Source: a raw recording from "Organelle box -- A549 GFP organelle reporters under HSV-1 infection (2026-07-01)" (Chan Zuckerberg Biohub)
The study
Live A549 human lung adenocarcinoma cells, each well carrying one GFP-tagged organelle marker, are left uninfected or infected with mCherry-tagged herpes simplex virus 1 (HSV-1) at MOI 3 and imaged on a spinning-disk confocal.

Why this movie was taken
It is one of 16 fields of infected well B5 with the G3BP1 marker; 9 fields of well A5 are uninfected controls. It was collected as part of a systematic set, not chosen for an event. Four panels show one field: top left, GFP-tagged G3BP1 (a marker for stress granules), a maximum projection that may not span the whole cell depth; top right, label-free phase, one plane; bottom left, viral mCherry, which fills infected cells, one plane; bottom right, Hoechst (DNA), one plane. Seven frames, at 0, 3, 6, 9, 12, 15 and 18 h after virus was added; 0.351 µm per pixel. Cells can move, divide or detach unseen between frames. Contrast is fixed, gamma is 0.7 and the brightest parts can saturate. Bleaching, drift and focus are not corrected. Fields of one well may overlap and are not independent replicates.

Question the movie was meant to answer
Do the G3BP1 signal, cell shape, nuclei and viral mCherry change over 18 h after virus is added, and if so, when and in which cells?

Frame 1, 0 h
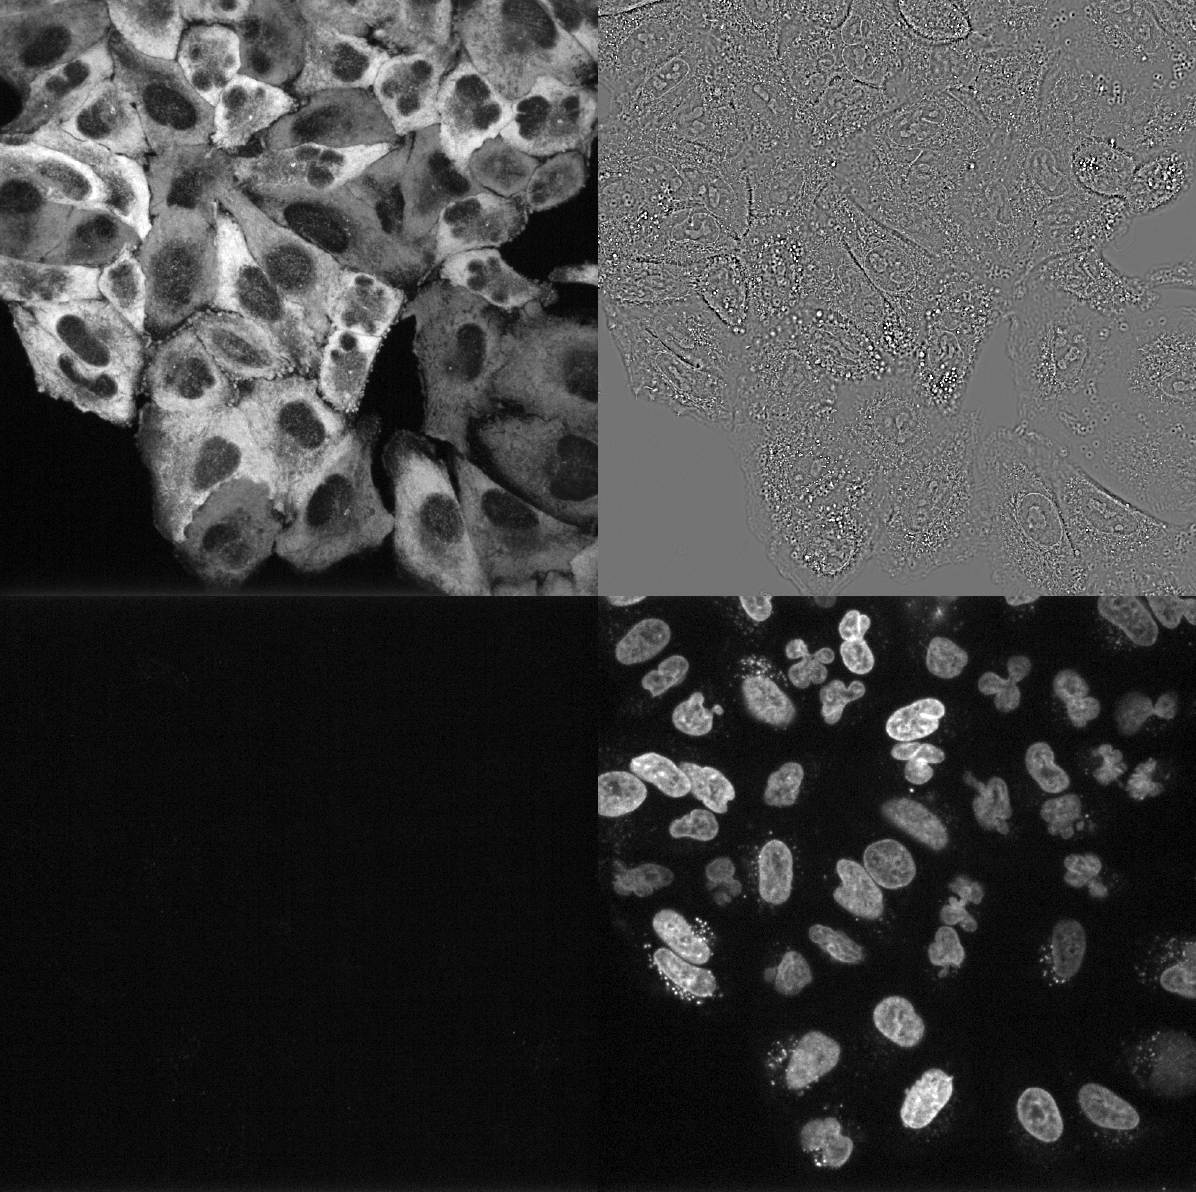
These A549 cells, an epithelial-like lung tumour line, grow as a nearly continuous sheet with cell-free gaps at its edges, and they have just met HSV-1. G3BP1 is an RNA-binding protein that is normally dispersed in the cytoplasm. When stress kinases such as PKR phosphorylate eIF2α and translation initiation stalls, G3BP1 condenses with the released mRNA into stress granules. HSV-1 is known to counter this response, with ICP34.5 reversing eIF2α phosphorylation and Us11 and vhs limiting PKR activation. The experiment therefore asks whether granules form at all as viral genes switch on, and how infection alters cell shape and nuclei.

At 0 h, the cells show no sign of viral expression: mCherry is at background everywhere. G3BP1 is mostly diffuse in the cytoplasm and excluded from nuclei, with only a few small specks and no clear stress granules. Its level differs between neighbours, probably reflecting unequal reporter expression or cell thickness. Most cells are spread and attached. Many nuclei are smooth ovals, but a sizeable group is deeply lobed, often in smaller cells. This precedes viral expression, so it is probably a pre-existing division or nuclear-envelope defect. Hoechst-positive dots beside some nuclei may be dye in endolysosomes or extranuclear DNA.

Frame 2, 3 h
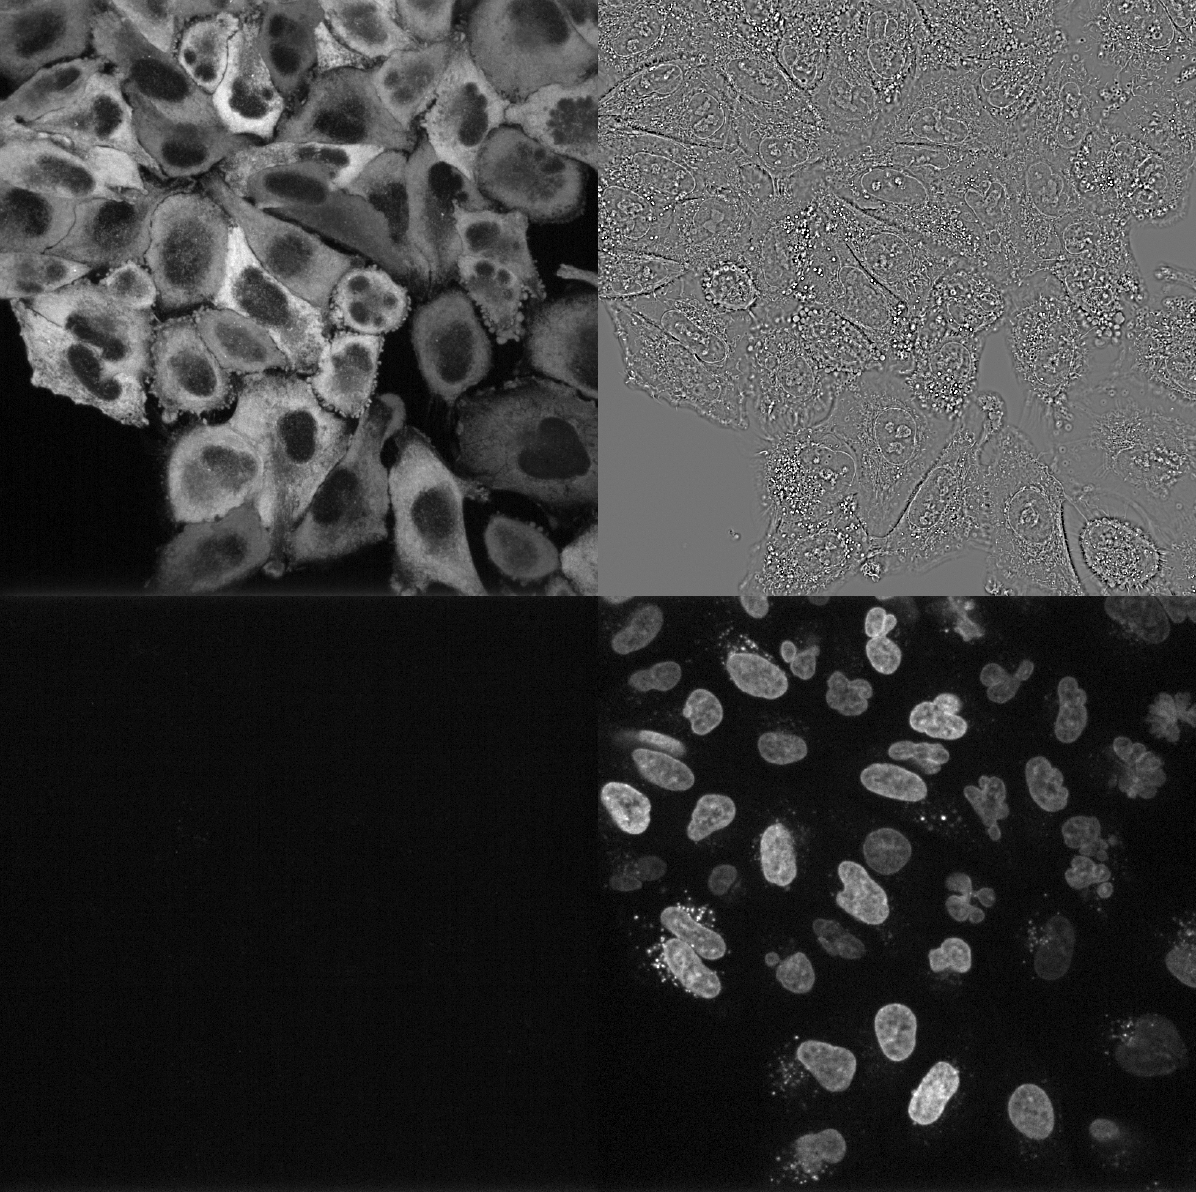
Cells beside the central gap and at the lower edge are pulling in and loosening contact before any viral mCherry is detectable. Several that were broad and flat at 0 h are now compact ovals, and thin strands, probably retraction fibres, trail from one of them. The change is still local: cells cover about 82% of the field, against 85% at 0 h, and many neighbours remain spread. Small blebs or beads, already on a few borders at 0 h, now fringe more of them.

HSV-1 is known to round cells within hours through early gene expression, actin remodelling and weakened adhesion, so this may be early cytopathic change. The dark mCherry does not rule that out, because reporter expression and fluorophore maturation take time. In three uninfected fields imaged alike, cells hold or extend their coverage over the same interval, so imaging alone is an unlikely cause.

G3BP1 stays diffuse, without clear stress granules. Its mean signal falls about 18%, more than in those uninfected fields (1 to 8%), for reasons the movie does not report. Most nuclei look little altered. The lobed ones include petal-like rosettes at the right edge, so such nuclei do not require detectable viral expression.

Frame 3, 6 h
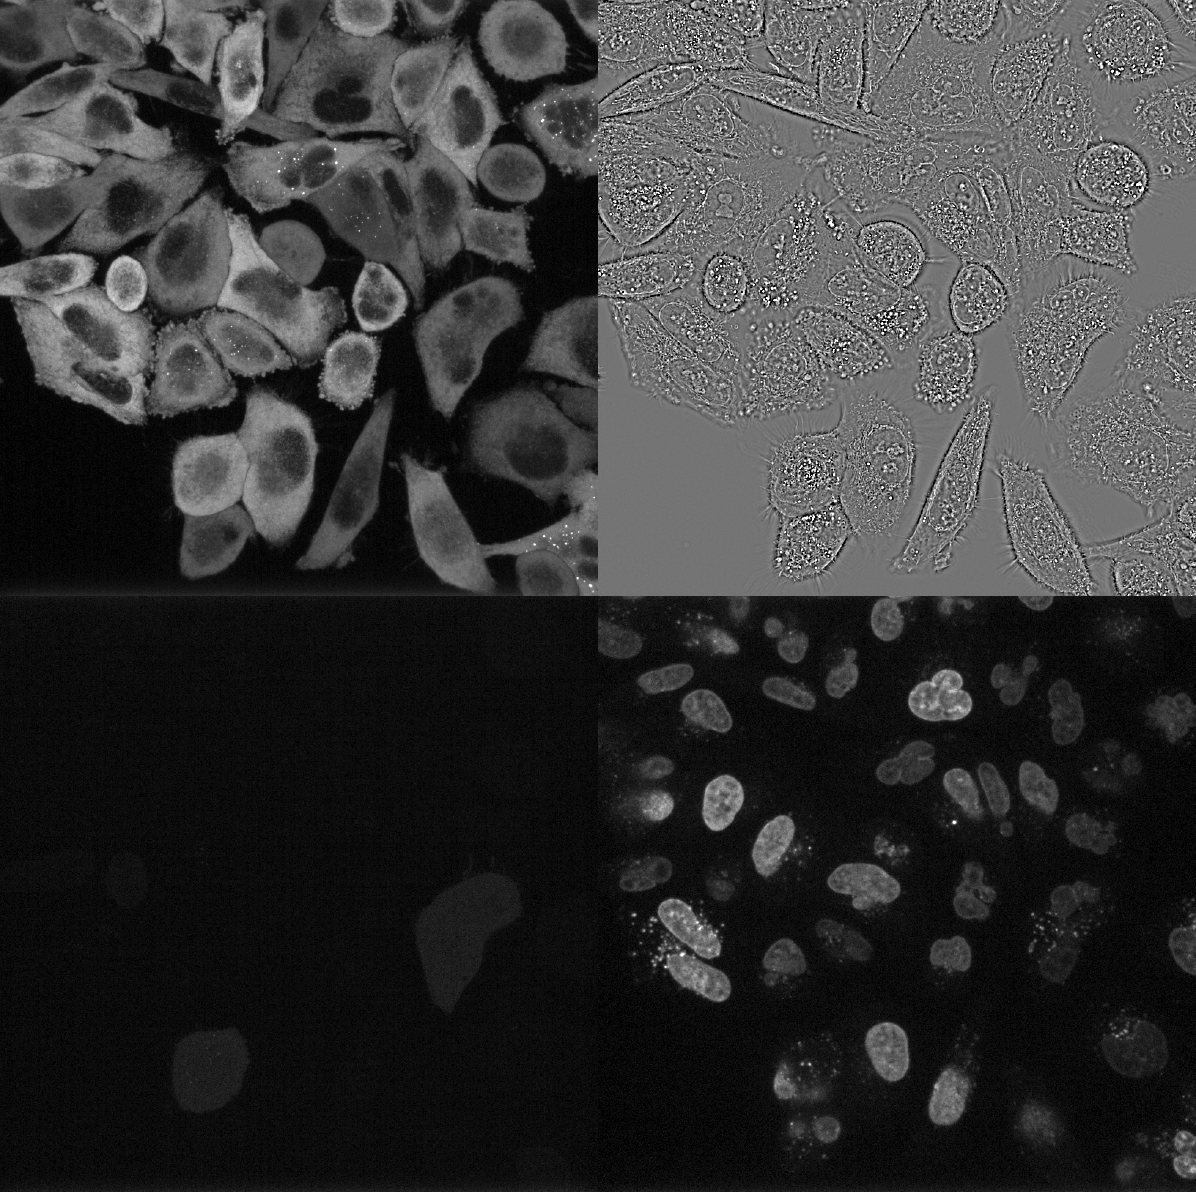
Viral gene expression is now detectable, and a separate subset of cells has begun condensing G3BP1. Faint mCherry fills a large cell right of centre and a compact cell at the lower left. It lies barely above background in a small rounded cell and about three others, and G3BP1 remains diffuse in all of these. In one of the faintest, an elongated cell at the left, Hoechst rings a rounded chromatin-poor hollow, perhaps a first replication compartment.

Bright G3BP1 foci instead dot about half a dozen cells at or near mCherry background, several with lobed nuclei. These are probably stress granules, though small RNase L-dependent bodies, known in A549 cells given dsRNA (PMC7008361), could look similar. Uninfected cells show scattered specks but rarely such clusters. The split fits viral suppression of granules, but few positives cannot establish it; the dark cells may be earlier in infection, abortively infected or uninfected and stressed.

Retraction is now general: cell coverage drops to about 71% as cells round or become spindle-shaped. The large mCherry-positive cell holds both an oval and a lobed nucleus where two cells adjoined at 3 h. One phase outline and one even mCherry fill enclose both, so these cells have probably fused.

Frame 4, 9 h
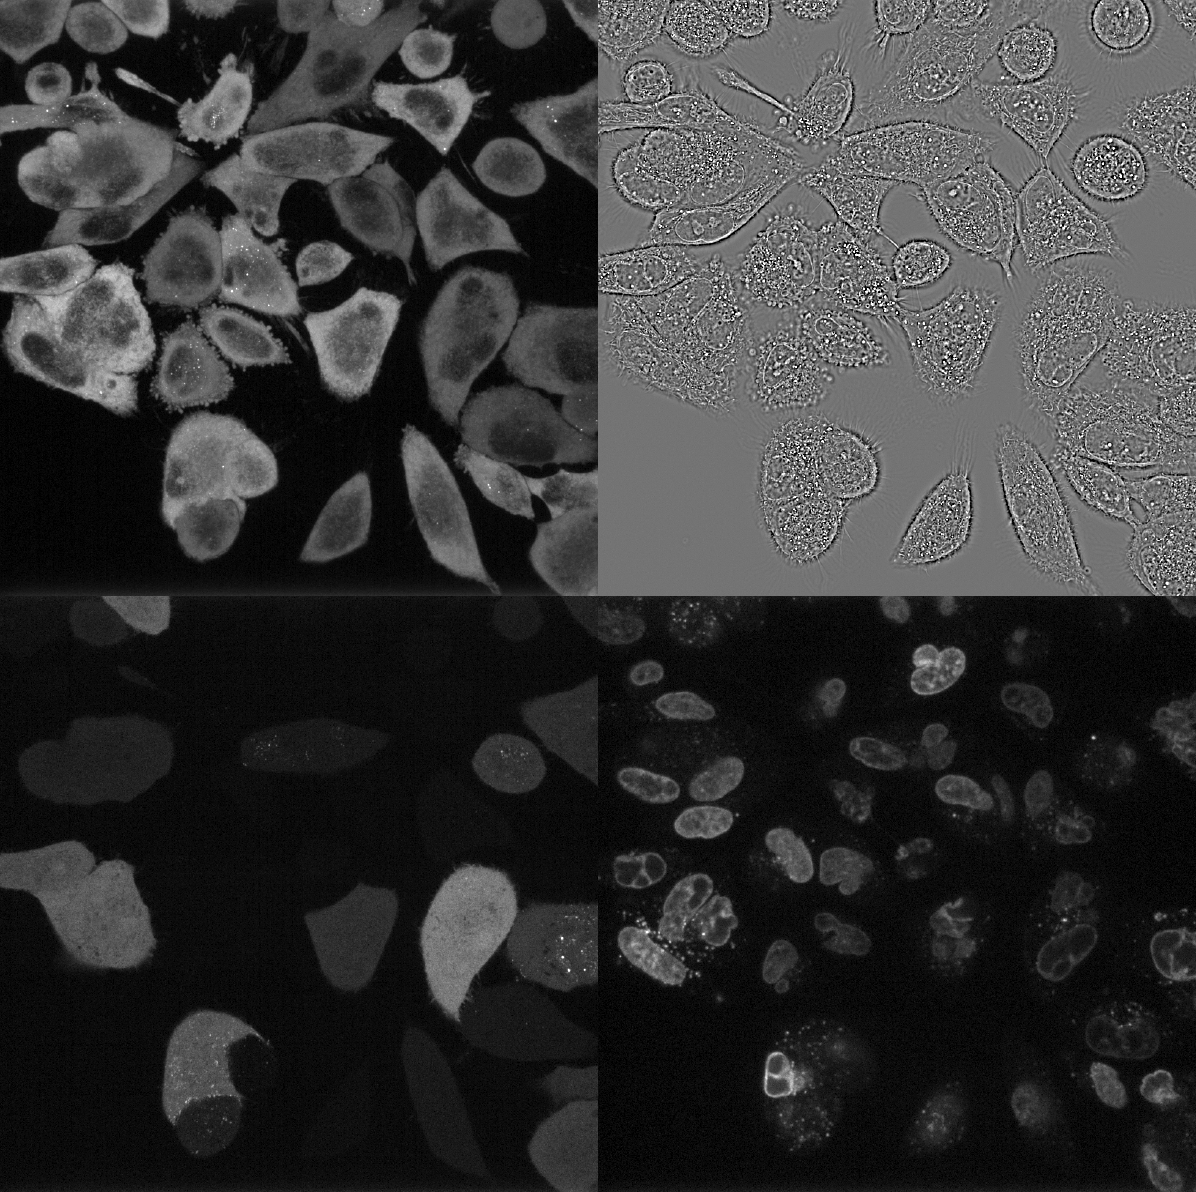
Infection has moved from a few expressing cells to many, and several nuclei now look reorganized for viral replication. mCherry has risen sharply in the large cell right of centre, is clear in about a dozen others and faint in more, and exceeds background over roughly 58% of the cell area, so infection is asynchronous. In several of the brighter cells, Hoechst outlines the nuclear rim and thin partitions around dark interiors. This fits viral replication compartments displacing host chromatin, as known for HSV-1 (PMC6832731), though no viral DNA marker confirms it.

The split seen at 6 h mostly holds: the brightest mCherry cells keep G3BP1 largely diffuse, while foci persist or newly appear in blebbed, mCherry-dark cells. It is not absolute. A multilobed cell at the right edge that had foci while dark is now mCherry-positive and keeps a few, and one of the compact lower-left cells has lost most of its foci while still dark.

Probable fusion continues. At the left, a small rounded mCherry-faint cell is gone as a separate body, and its neighbour is now bright and holds an extra lobed nucleus; overlap is not excluded. At the bottom, a bright cell keeps sharp mCherry boundaries with two dimmer neighbours, so contact alone has not joined them.

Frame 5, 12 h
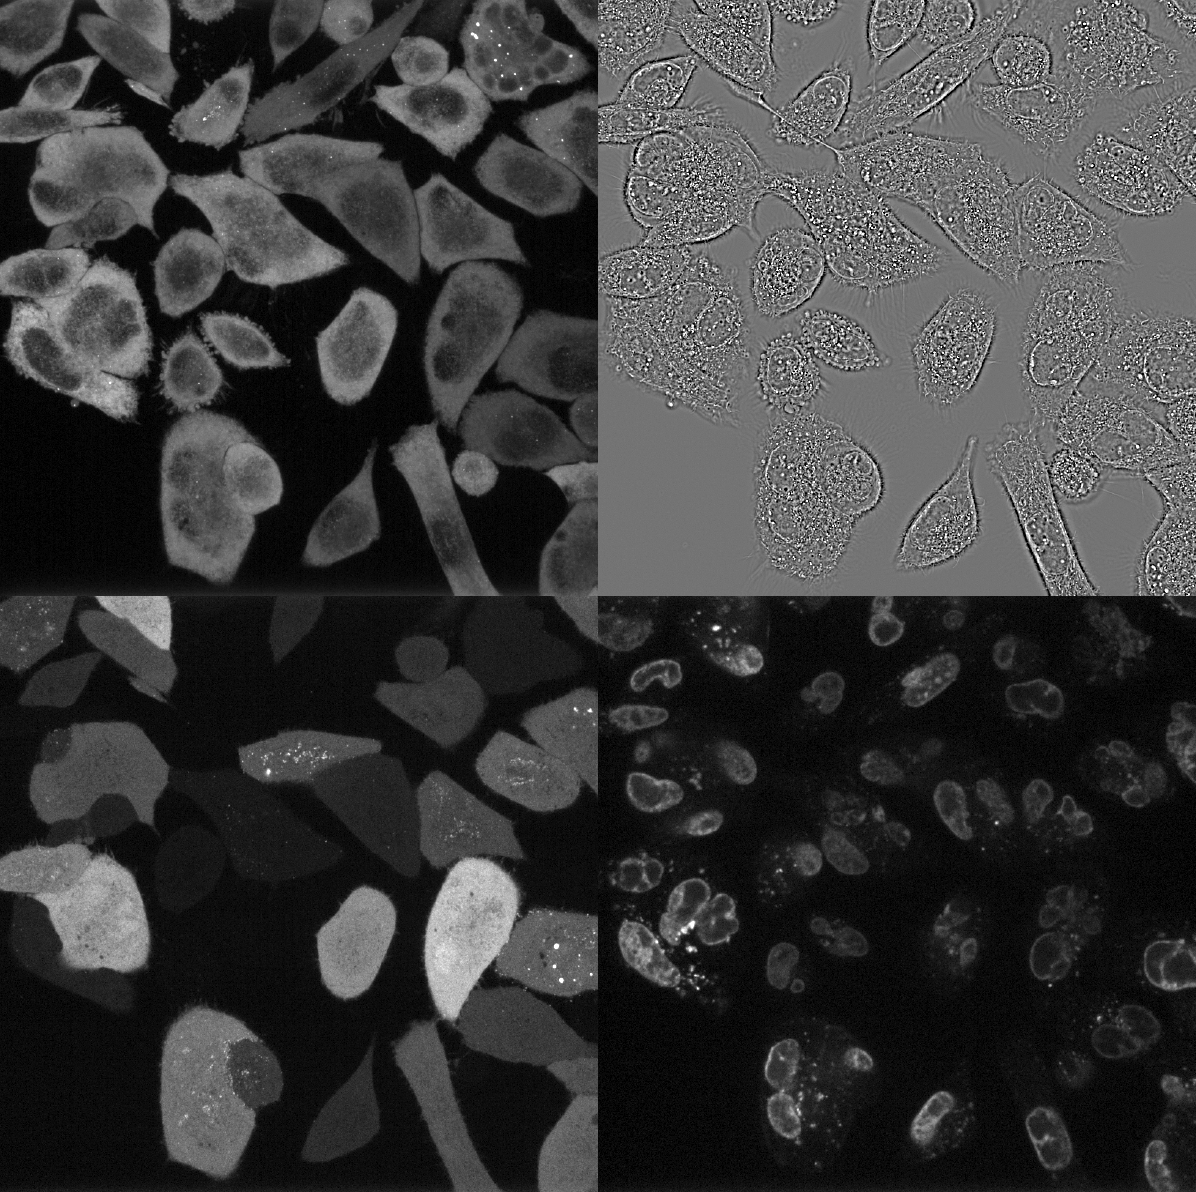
Viral expression has spread to most of the sheet: mCherry now fills many previously dark cells, and a central cell brightens sharply as it rounds into an oval. More Hoechst-stained nuclei show bright rims around dark interiors, consistent with growing replication compartments. Bright mCherry puncta in several positive cells could be aggregates or lysosomal mCherry.

G3BP1 foci are now sparse in the central group, where faint mCherry has appeared. They have also nearly gone from both compact lower-left cells, whose mCherry is still near background and whose margins are still beaded. Granules there resolve before the reporter is detectable, so either viral antagonists act below detection or the stress eases on its own. Conspicuous foci remain in an mCherry-dark upper cell and mark an upper-right cell with faint mCherry and a rosette of nuclear lobes, so low expression can coincide with granules.

Rounding is not one-way: a round cell at the right and several central cells have spread. At the bottom, the dim lower neighbour, about fivefold fainter than the bright cell at 9 h, now matches it closely with no boundary, and two rimmed nuclei lie in one outline. Cytoplasmic mixing by fusion is the likely reading, while the other neighbour stays distinct.

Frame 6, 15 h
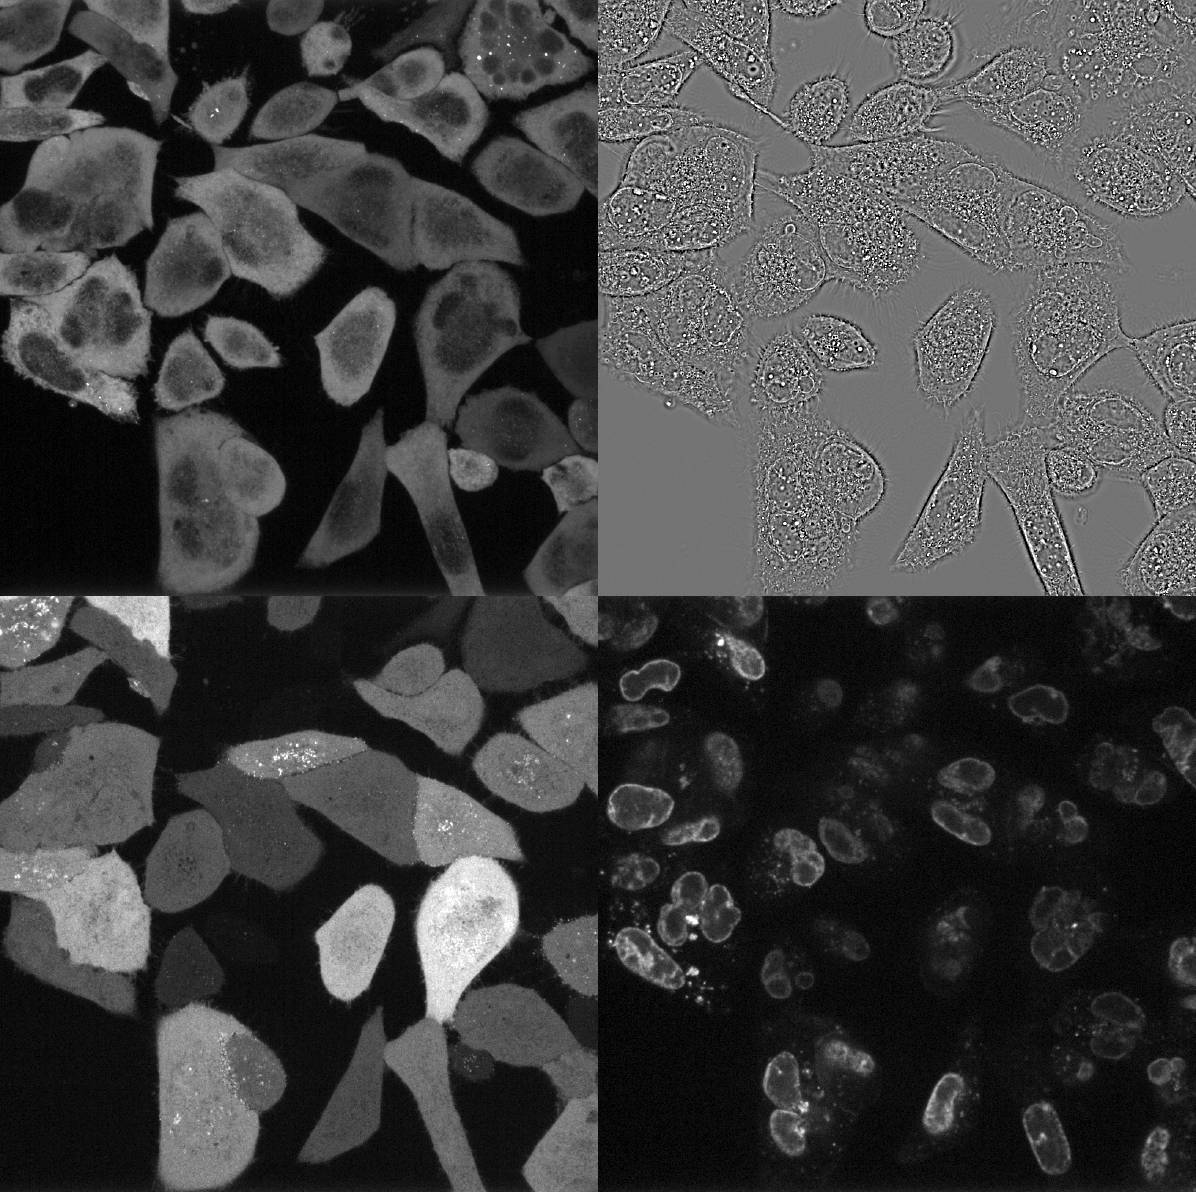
Most cells are now expressing viral genes, with late starters gaining fastest in proportion: the central group that had G3BP1 foci at 6 to 9 h fills with mCherry while its G3BP1 is largely diffuse. The compact lower-left pair also turns positive only now, after its foci had already faded. This order fits antagonists acting below detection or spontaneous recovery. The multilobed upper-right cell keeps distinct foci as its mCherry rises, so expression alone does not guarantee dissolution. A contracted, mCherry-dark upper cell also keeps its foci.

Fine mCherry puncta increasingly line several cell contacts, clearest around the cell nestled against the large bottom one. HSV-1 is known to send virions to junctions for cell-to-cell spread, but vesicles or aggregates could look the same.

In the bright left and right-hand cells, the nuclei that came to share one cytoplasm are now packed into rosettes, as in small syncytia. Not every rosette means fusion, because petal-lobed nuclei existed before expression. In the upper-left mass, mCherry now matches that of a lower neighbour, yet a faint seam remains, so equal brightness need not mean mixing. Elsewhere, sharp mCherry steps show that neighbours remain separate, and most cells stay attached.

